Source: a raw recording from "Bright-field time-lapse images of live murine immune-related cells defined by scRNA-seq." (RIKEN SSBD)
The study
Single live mouse cells were filmed in bright field, then isolated by an automated cell picker and profiled by single-cell RNA sequencing, which gave each cell its type. One set covers three cell lines (T cell, leukemia, hematopoietic progenitor), imaged as a mixture (inferred from the file name); another covers primary blood CD4+ T, CD8+ T and B cells.

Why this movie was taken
It is one of many single-cell recordings pairing live images with a sequencing-based identity; it was not chosen for a particular event. This cell was assigned to the hematopoietic progenitor line. Greyscale transmitted light, one focal plane, Nikon Ti2-E, 20x objective; there is no marker, and brightness is optical contrast that depends on focus. 30 frames, 1 min apart, 0 to 29 min. The field is a 32 x 32 µm crop, 0.08 µm per pixel as shown, enlarged 4x from 100 x 100 px with fixed contrast, so fine detail is limited. The crop appears re-centred on the cell in each frame (inferred), so travel cannot be read. No treatment, stimulus or control is recorded; medium, temperature and substrate are unknown.

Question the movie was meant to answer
No specific question is recorded; what do this cell's shape, outline and internal texture look like over 29 min, and do they change?

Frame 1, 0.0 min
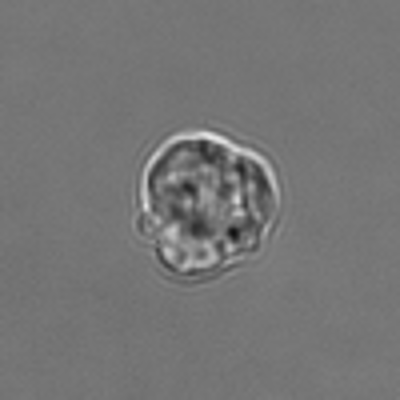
This hematopoietic progenitor line cell, identified by its transcriptome, is rounded and probably not spread on its substrate, so a thin actomyosin cortex under the plasma membrane should largely set its shape against internal pressure. In such cells a large nucleus usually fills most of the volume, with mitochondria, vesicles and granules packed into the remaining cytoplasm. Where the cortex weakens or the membrane detaches from it, pressure pushes out a bleb; in other cells blebs expand for about 10–30 s, and rebuilt actin and myosin then pull them back over 1–2 min (PMC4632591). The recording applies no known stimulus, so it probes how this surface and interior behave on their own over half an hour.

At the start the cell is intact but not resting as a simple sphere. It is about 11–12 µm across, with a sharp, continuous border over most of its surface, broad lobes separated by a shallow indentation, and a small bud-like protrusion of 1–2 µm on one flank, probably a bleb. Next to that bud, a paler bulge holds a few small bodies, perhaps organelle-containing cytoplasm. The rest of the interior is coarsely mottled, and no nuclear edge can be traced with confidence, partly because contrast depends on focus. Uneven cortical tension in a living cell would explain this shape; early injury or apoptosis could too, and one frame cannot separate them.

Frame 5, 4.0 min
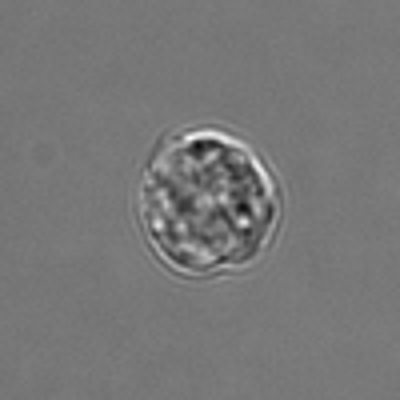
The cell keeps remodelling its surface, and each distortion is short-lived, as expected if its cortex is repeatedly yielding and being rebuilt. The small bud is gone within the first minute, and by 2 min the outline is nearly round. At 3 min a blunt, pale bulge tapers from the flank opposite the strongest border, and by 4 min that side is rounded again, with a new shallow notch. Myosin contracting a refilled cortex probably draws such protrusions back, while pressure pushes out another weak patch. An unattached cell could also roll, carrying the bud out of the focal plane, and one-minute sampling cannot exclude that.

Diameter stays near 11 µm, and protrusions do not accumulate, which weakens the injury or apoptosis reading without ruling it out. Dark and bright bodies change place every minute, so organelles are probably being stirred or the cell is turning. A pale seam crossing the interior at 1 min, fainter at 2 min, could be a nuclear fold, but it is not traceable at 4 min.

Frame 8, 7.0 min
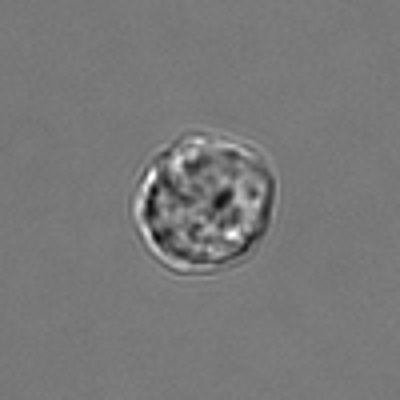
The cell now deforms over much of its surface at once instead of at one flank, then largely rounds up again. The 4 min notch is gone by 5 min, when blunt corners stand out between straighter stretches of border. At 6 min the outline is almost diamond-shaped, with a pale, shallow bulge on one shoulder, and by 7 min only a low bulge holding a few bright bodies remains obvious. Several cortical patches probably yield while neighbouring ones stay taut, and contraction then evens out the tension. Actin-driven ruffles could give similar corners, and bright field cannot tell them from blebs.

Single organelles cannot be followed from minute to minute, and the strongest border contrast moves to a different flank. Rolling or a focus change therefore probably adds to any stirring. A dark body about 1.5 µm long near the centre at 7 min could be a nucleolus or an organelle cluster. Diameter holds near 11 µm with no fragmentation, so reversible surface activity remains the better reading than injury.

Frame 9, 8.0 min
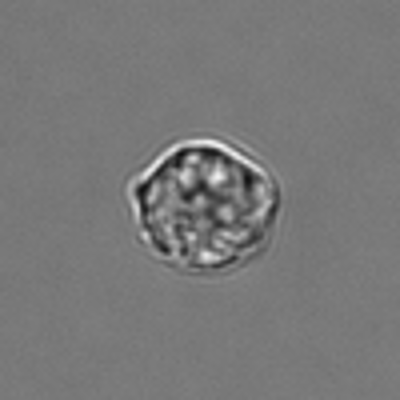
The cell has pulled in its low bulge and is now drawn into a blunt, angular dome on that side, so tension across its surface is again uneven. Where the bulge sat at 7 min, a smooth, continuous border now runs in nearly straight stretches that meet at a pointed corner on one flank. Actomyosin contraction probably flattened this side, while the corner marks a small protrusion or a place where the cortex gave way. The opposite side is rounder but rougher, with a broken border and small pale bodies at the edge, perhaps tiny blebs or folds.

The cell is now about 12 µm wide and just under 11 µm across the other way, consistent with deformation without clear swelling or shrinkage. The central dark body is no longer recognisable, and several pale, rounded bodies of 1–1.5 µm, possibly vesicles, lie beneath the smooth border. So complete a change in one minute suggests rolling or refocusing as well as stirring, and leaves the suggested nucleolus unsupported.

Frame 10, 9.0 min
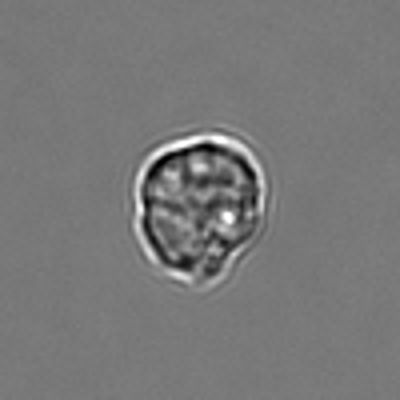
The cell has lost its angular dome and pointed corner within a minute and now puts out a blunt protrusion, so the site of outward deformation has moved again. The protrusion is about 2–3 µm wide and sits on the side that was rough and broken at 8 min, where weaker cortex could have let cytoplasm push outward. Its border curves inward on one side of its base, and it holds small dark and pale bodies. Fresh blebs usually start clear of organelles, so this may be an older bleb or a contracted, tail-like lobe; one frame cannot tell.

Elsewhere the border is rounded and nearly continuous, apart from a shallow notch on one flank, suggesting more even tension. The cell is now about 12–13 µm along the protrusion's axis and 10–11 µm across, so the long axis has turned by roughly a right angle. The profile is about 10% larger in area than at 8 min, but depth is unseen and the border was faint then, so a volume change cannot be read. Rolling could contribute. A compact, very bright body of about 1 µm may be a vesicle or granule brought into focus.

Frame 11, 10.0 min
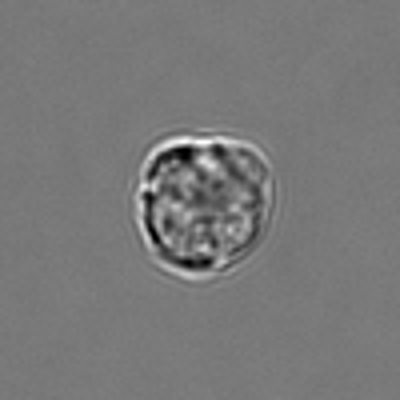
The cell has drawn in the blunt protrusion within a minute while a broad, low bulge has appeared on another shoulder, so outward deformation again changes site rather than building up. Where the protrusion stood, the border is now nearly flush but thin and interrupted, with a faint doubled line that may be slack membrane folding as the cortex contracts beneath it. This quick loss argues against a stable, tail-like lobe. It fits a retracting bleb, which takes 1–2 min to withdraw in other cells (PMC4632591), but a contraction-driven lobe could relax as fast, and rolling could also hide it.

The new bulge is about 3–4 µm wide and paler than most of the interior, and an oblique dark band separates it from the cell body. In blebbing cells, organelle-rich cytoplasm can stay behind the base of a bleb, so the band may be the edge of that cytoplasm; a membrane fold or a nuclear edge is equally possible. The old cortex itself is too thin, about 200 nm in other cells (PMC8263306), to be seen here. The cell remains about 11–12 µm across with no fragments. The very bright body is no longer recognisable, so it probably moved or left focus.

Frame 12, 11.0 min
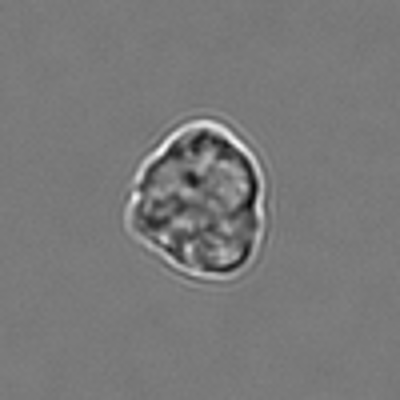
The cell has pulled itself into a blunt, three-cornered form, so its surface is now deforming as a whole rather than pushing out a single bulge. The pale shoulder bulge of 10 min is no longer distinct, and the thin, interrupted border has become nearly continuous. Broad lobes now meet at shallow indentations and one flattened flank. Contractile cortex probably tightens at these inward stretches and displaces cytoplasm into the lobes, although rolling could also present a different profile.

The cell now measures about 12–13 µm along its long axis and 10–11 µm across, with no fragments; this fits elongation, but depth is unseen, so constant volume cannot be shown. A dark line curves inward from one indentation beside a smoother, rounded region. It could be a membrane furrow or part of a nuclear edge, while the dark body of about 1 µm nearby could be a nucleolus or granule. Coarser texture on the opposite side hints at uneven organelle packing, but focus could produce this too.

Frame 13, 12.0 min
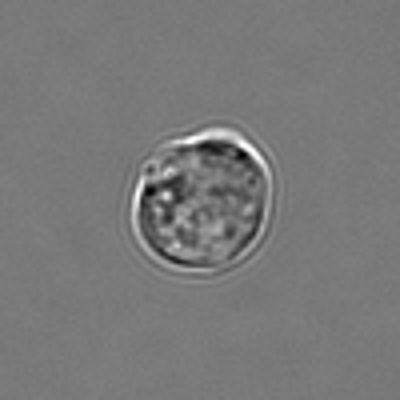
The cell has relaxed from its three-cornered form back to a nearly round one within a minute, so even this whole-cell deformation is reversible. The lobes and flattened flank are gone, and a smooth, continuous border curves around more than half of the cell, as expected when cortical tension evens out. Its two axes are now both about 11 µm, with no fragments, although rolling to an end-on view could also shorten the long axis.

Two places still depart from a sphere: a low, broad cap with a strong border, and next to it a 3–4 µm stretch where the border is faint. A small ringed body of about 1 µm sits at the end of that stretch, perhaps a tiny bleb or a vesicle just under the membrane. The weak stretch could be a thin, recently yielded cortex, or simply membrane tilted out of focus.

The inward dark line is no longer visible, which slightly favours a transient furrow over a nuclear edge. The dark central body cannot be recognised either, so its identity stays open.

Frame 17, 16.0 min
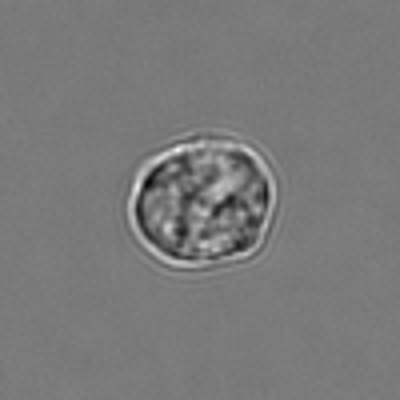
The cell pushes out its broadest lobe yet and loses it within a minute, so even a large yield of its surface seems reversible. At 13 min the lobe extends about 3 µm beyond a notch, making the cell about 12.5 µm long. It holds coarse, granular cytoplasm, so organelles had already entered it, or a whole sector was squeezed outward by contraction nearby. By 14 min only a blunt corner remains, but the whole profile is also about 15% smaller in area, its smallest so far, with a border faint around half the cell; it is broader again at 15 min. So brief a loss is unlikely to be real shrinkage. The cell probably turned its long axis toward the viewer or left focus, which could have hidden part of the lobe. One side is flattened at 15 min, and by 16 min the cell is a smooth oval, about 12 by 10.5 µm, with an almost continuous border and one shallow dent, as expected if tension has evened out.

At 13 min a curved edge separates the lobe from a large, rounder, finer-textured region. This may be the nucleus, with organelles crowded to one side, or a furrow at the lobe's base. From 12 to 14 min coarse bodies lie beside the faint border, hinting that weak cortex and organelle-rich cytoplasm coincide, though focus could link them too.

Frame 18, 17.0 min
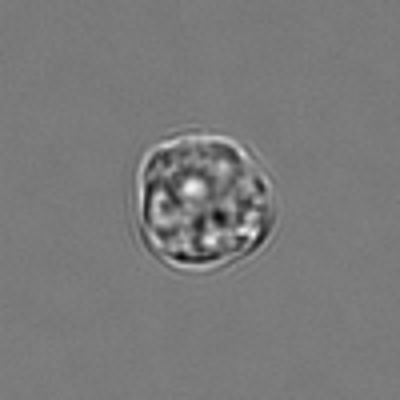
The cell has lost its smooth oval form within a minute, and the flank that held the shallow dent at 16 min now bears a low, broad bulge. Its long axis has shortened to about 11–12 µm, nearly equal to the other axis, with flattened stretches and blunt shoulders. Cortical tension has probably become uneven again, letting that flank yield while neighbouring cortex stays taut; an end-on roll would also shorten the profile.

Along the bulge the border is faint, and bright and dark bodies crowd beneath it, repeating the pairing of weak border and coarse cytoplasm seen from 12 to 14 min. At one end, an inner line lies under a thin dark crescent, perhaps the edge of organelle-rich cytoplasm beneath a shallow bleb, or a tilted membrane fold.

A bright, round body of about 1.5 µm now stands out near the centre, possibly a vacuole or large vesicle. Interior contrast is sharper generally, so refocusing may have revealed it. No fragments or clear shrinkage accompany the change.

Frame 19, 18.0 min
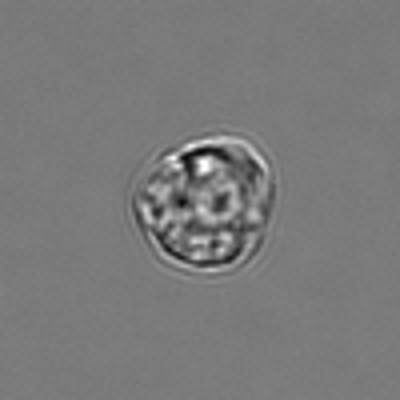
The cell has drawn in the low bulge within a minute and now yields on the opposite side, which tapers into a blunt, sloping shoulder. Where the bulge stood, the flank is smoother and ends in an angular corner, suggesting that contraction has taken up this patch while tension shifted elsewhere. Both axes remain about 11 µm, with no fragments, so the change again looks like redistribution rather than swelling or shrinkage.

The tapered side has a faint border with coarse bodies beneath it, repeating the earlier pairing, but the former bulge also has a faint stretch without such crowding, so the pairing is not strict. A very bright body of about 1.5 µm lies just under the border beneath a thick dark arc. It could be the central body of 17 min displaced by about 2 µm, or another vesicle; the arc may be a membrane fold. Near the centre, a pale ring surrounds a dark body, perhaps a nucleolus or a vacuole. Rolling could explain much of this rearrangement.

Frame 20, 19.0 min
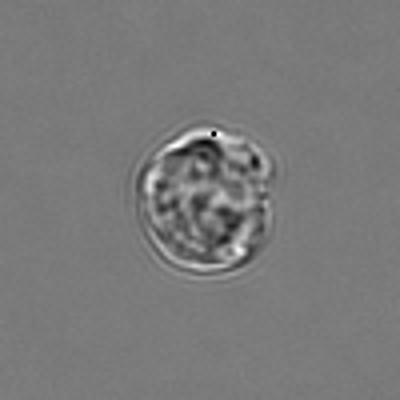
The cell has rounded up the tapered shoulder of 18 min within a minute, while the opposite flank gives way beside its former angular corner. The recovered side now has a smoother, better-defined border, as expected if contraction restored tension there. At the corner, a low lobe about 3 µm wide holds a dark body of just under 1 µm, and the flank next to it is slightly indented with a broken, beaded border. This may be a shallow bleb already containing cytoplasm, next to crumpled membrane or tiny blebs.

Between the two sides, the thick dark arc persists under a newly raised, blunt dome, which argues against a complete roll, though a partial turn remains possible. Its persistence fits a membrane fold, but optical fringes could also contribute. The very bright body beneath it has faded, and the central ringed body is no longer recognisable, so neither is identified. The sharp black dot in the border is probably pixel overflow, not a granule. The cell measures about 11.5 by 10.5–11 µm, with no fragments.

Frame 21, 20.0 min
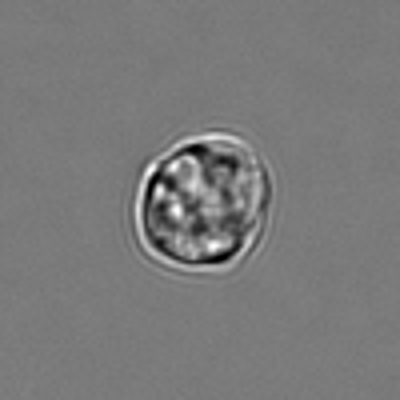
The cell has taken in the low lobe and raised dome of 19 min and is rounder, with a smooth border over most of its circumference, as expected if cortical tension has largely evened out. It measures about 11 µm both ways, with no fragments.

The flank that was indented and beaded now bows outward as a shallow, pale crescent, roughly 5 µm long and up to 1 µm deep. A bright inner line separates it from coarse cytoplasm. This probably marks a new, low bleb, its membrane lifted off old cortex and its space still clear of organelles; a tilted membrane fold could look similar. Crumpled membrane there at 19 min could have supplied slack for the expansion.

The dark body in the former lobe is not recognisable. Bright bodies and a ringed body of about 2 µm, perhaps a vacuole, stand out opposite the crescent, but a new dark rim beneath the border suggests that refocusing contributes. The thick dark arc is now broken up, so a stable fold is less likely.

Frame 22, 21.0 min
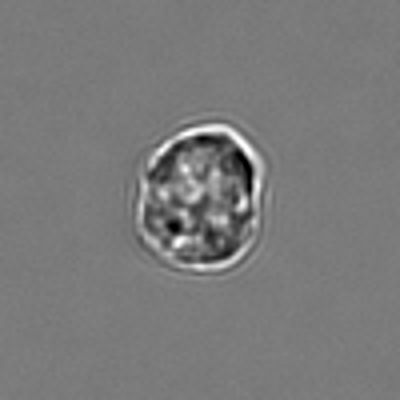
The cell has taken back the pale crescent within a minute and become a slightly elongated, angular form, so this low bleb was as short-lived as the earlier protrusions. Along that flank the border now runs single and nearly straight, even slightly drawn in, with a bright body close beneath it. Contraction of a refilled cortex would reseat the membrane this way and let cytoplasm return to the edge; a tilted fold turning out of view is the alternative.

Next to the former crescent, two blunt corners frame a straight, strongly outlined stretch, while the opposite flank has a shallow notch with a weak border, so tension is uneven again. The cell measures about 11.5 by 10 µm, without fragments or clear shrinkage.

The dark rim beneath the border has weakened on its former flank and thickened near the corners, suggesting a turn or tilt. A compact dark body of just over 1 µm appears off-centre, perhaps a granule, and a ringed body nearer the centre may be the earlier possible vacuole, displaced about 2 µm.

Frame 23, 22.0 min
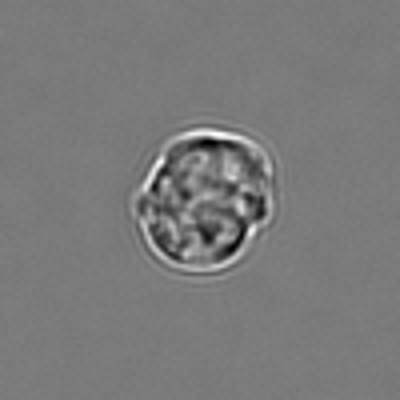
The cell yields at two sites on opposite flanks at once, while the cortex between them stays taut or tightens. The former crescent flank, flat at 21 min, now carries a lobe about 5 µm long that ends in an abrupt step. Opposite, a small bud about 2 µm wide pushes out just beside the earlier weak notch. Both patches had probably not fully regained cortical strength, so pressure reopened them, although a turn could also bring existing bulges into profile.

The lobe's border is weak, and dark bodies already lie beneath it. A bright body, perhaps the one near this edge at 21 min, now sits deeper inside, as expected if the surface moved outward past it. Between the protrusions, one side forms a smooth arc and the other has lost its two blunt corners.

The cell now measures about 12 by 10.5 µm, with its long axis oblique to the line joining the two protrusions, so they mark local yielding on a cell that is still elongated, as it was at 21 min. It has no fragments. The compact dark body is no longer recognisable. A curved pale seam crosses the interior, but one frame cannot distinguish a nuclear edge from a fold.

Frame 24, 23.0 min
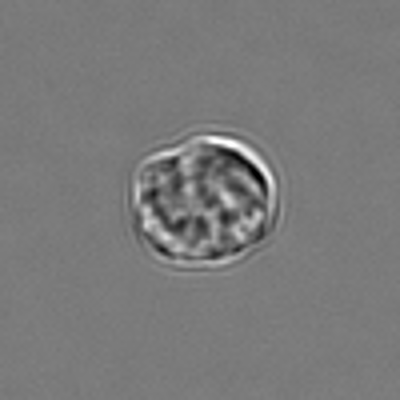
The cell has drawn the two protrusions of 22 min into a smoother outline within a minute, while its surface gives way more broadly beside the former bud. The distinct bud is gone, and a blunt shoulder about 4–5 µm wide now occupies that side, set off from the neighbouring dome by a shallow indentation. The bud may have widened as adjoining cortex yielded, or retracted while a separate patch bulged. On the opposite flank, the abrupt step is reduced to a low corner with a faint border and coarse bodies beneath it, consistent with partial retraction.

The strongest border and its thick dark rim have shifted around the cell toward that retracting lobe, and the shoulder and corner lie slightly farther around in the same direction, so a partial turn probably contributes. The cell measures about 11.5 by 10.5 µm, with no fragments. The curved pale seam is no longer recognisable, leaving it unsupported as a nuclear edge, and pale bodies now form a band beneath one flank, perhaps redistributed organelles.

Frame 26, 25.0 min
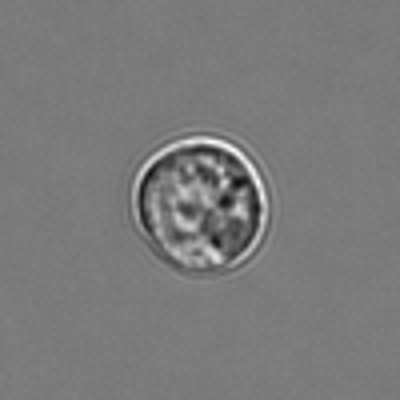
The cell takes back the broad shoulder and low corner of 23 min and reaches one of its most nearly spherical forms, so cortical tension has probably become more even around most of the surface. Recovery runs in two steps. By 24 min both protrusions are gone and the cell is slightly egg-shaped, with its long axis turned by about a right angle. By 25 min it measures about 11 µm both ways, with no fragments.

One stretch, about 4–5 µm long, stays slightly flattened with a faint border, and coarse pale bodies crowd beneath its end. Pale bodies have lain near this flank since 23 min, so organelles may be packed there and a complete roll is less likely, though a partial turn or tilt remains possible.

A dark body in an incomplete pale ring near the centre, and several compact dark bodies of about 1 µm to one side, now stand out; they may be a nucleolus or vacuole, and granules. The dark rim beneath the border is also more uniform, so refocusing may have revealed them.

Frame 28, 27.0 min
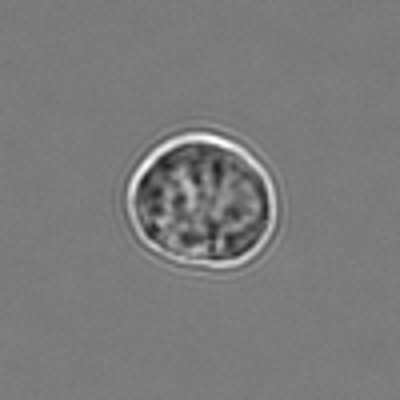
The cell gives up its near-spherical form in two steps: one flank yields again, then the whole surface regains a continuous border as the cell flattens into a broad oval. At 26 min the faint flank has widened to include a neighbouring stretch that was sharply bordered at 25 min. A thin grey crescent there lies outside a row of pale bodies, probably a shallow bleb still clear of organelles, or membrane tilted out of focus.

By 27 min the crescent is gone and the border is closed all around, with one shallow dent beside a low, rounded lobe. Contraction of rebuilt cortex would explain this, but the border is more uniform and the interior softer, so refocusing probably contributes. The pale row fades along with the weak border, so focus may account for part of their earlier pairing.

The cell measures about 12 by 11 µm, without fragments; the slightly larger profile could reflect flattening, a turn or focus, rather than swelling. A dark streak runs inward near the dent, possibly a furrow, but it is unconfirmed.

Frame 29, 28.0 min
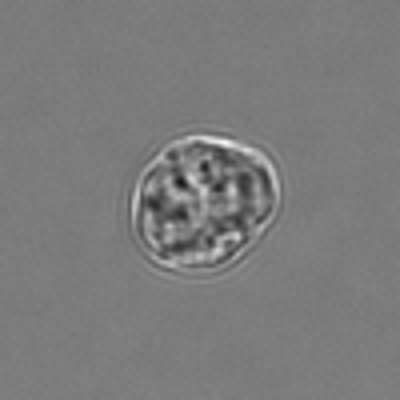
The cell loses its even oval within a minute and becomes blunt and angular, so its cortical tension has probably become uneven again. The flank that carried the low, rounded lobe at 27 min now runs nearly straight and slightly drawn in, while the neighbouring side projects as a broad, blunt shoulder. Contraction at the first site may have pushed cytoplasm toward the second, although a partial turn could shift the same lobe around the outline. The cell measures about 12–13 by 11 µm, with no fragments. Its border is too faint around half the cell to judge any change in size, and profiles as large as that of 27 min were already present at 3 and 11 min, so swelling is not shown.

On the flank away from the shoulder, an inner pale line lies under a narrow crescent less than 1 µm deep, perhaps a shallow bleb over organelle-rich cytoplasm or a tilted membrane. Pale bodies stand out again beneath a weak border, and compact dark bodies of about 1 µm, probably granules, reappear. Their joint return as the interior sharpens strengthens the case that focus contributes to that pairing. The inward dark streak is no longer recognisable, leaving a furrow unsupported.

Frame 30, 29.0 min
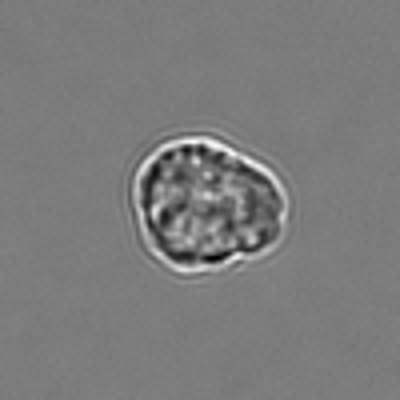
The cell ends the recording still remodelling: the blunt shoulder of 28 min has become a broad lobe, making the outline pear-shaped. A shallow inward curve on one side and a sharper notch on the other now set off the lobe. Tightening cortex at this incipient neck probably squeezes cytoplasm into the lobe, although a partial turn could bring an existing bulge into profile. Near its tip, a curved dark band bounds finer, greyer cytoplasm, perhaps the edge of the organelle-rich cytoplasm with a clearer cap beyond it, or a membrane fold.

The narrow crescent on the far flank is gone, so a shallow bleb there may have been reabsorbed. However, the border and its dark inner rim are stronger around most of the cell, and the compact dark bodies have largely faded, so refocusing contributes.

The cell measures about 13 by 11 µm, without visible fragments, and its profile is about as large as in the three-cornered form of 11 min. Over 29 min its distortions repeatedly recovered, favouring living cortical activity over progressive injury; whether this last lobe retracts is unrecorded.

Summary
This hematopoietic progenitor cell behaves as expected of a pressurised body held in by a contractile actomyosin cortex. Where the cortex probably weakens, cytoplasm pushes out; where it is rebuilt and tightens, the surface is drawn back. Neither actin nor myosin was labelled, so this mechanism is inferred from shape and from other cells, where blebs expand in about 10–30 s and retract over 1–2 min (PMC4632591).

The cell began lobed with a small bud (0 min), which was gone by 1 min. Bulges then came and went: a diamond-like outline at 6 min, a blunt protrusion at 9 min, a pale shoulder at 10 min and a three-cornered form at 11 min that largely rounded up by 12 min. The broadest mid-recording lobe (13 min) shrank to a corner by 14 min, but the whole profile was also about 15% smaller in that frame and broader again at 15 min, so a turn or focus change contributed. A pale crescent (20 min) was gone at 21 min, and two opposite flanks protruded at 22 min. The cell was nearly spherical at 25 min, angular at 28 min and pear-shaped at 29 min. On average the outline at one minute did not predict where the cell bulged at the next. It stayed about 10–13 µm across without visible fragments or a lasting change in size.

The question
The movie answers this partly. Shape and outline clearly change: the cell alternates between nearly round (2, 15, 25 min) and lobed or angular (0, 11, 13, 22, 29 min), usually within a minute or two. Its border is continuous in some frames and locally faint or broken in others (8, 10, 19 min).

The interior stays coarsely mottled, but its pattern is no more alike after one minute than after five, even allowing for turning in the image plane. Stirring, out-of-plane rolling and refocusing cannot be separated. Turning is plausible: in another cell of this line that stays nearly round, a single dark granule shifts around the interior from minute to minute. No nucleus or organelle could be identified or followed with confidence here. Cell volume, migration and the cause of the deformations are not answered. Of three other cells of this line, two reshape about as much per minute and one changes about half as much, so this activity is neither unusual nor universal; four cells cannot define the line.

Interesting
1. One flank deformed repeatedly: indented and beaded at 19 min, a pale crescent at 20, flat at 21, lobed at 22. Slack membrane or incompletely rebuilt cortex could make a patch yield again. Confidence is low, because a turn could mimic this. Fast three-dimensional imaging of membrane and F-actin would test it; if yielding is local, the same patch should reopen while its actin is sparse.

2. Some protrusions looked pale (10, 20 min), others granular (13, 19 min). These could be bleb stages, or blebs versus contraction-driven lobes. Confidence is low. Imaging membrane, actin and mitochondria every second would show whether organelles enter late; inhibiting myosin or Arp2/3 would help separate blebs from actin-driven protrusions.

3. The recording ends with a broad lobe beyond an incipient neck (28–29 min). This could be another transient lobe, as at 11 and 13 min, or the start of polarisation; the profile is no larger than at 11 min, so swelling is not indicated. Confidence is low. Longer recordings with myosin and volume measurements, on adhesive and non-adhesive surfaces, would distinguish them.

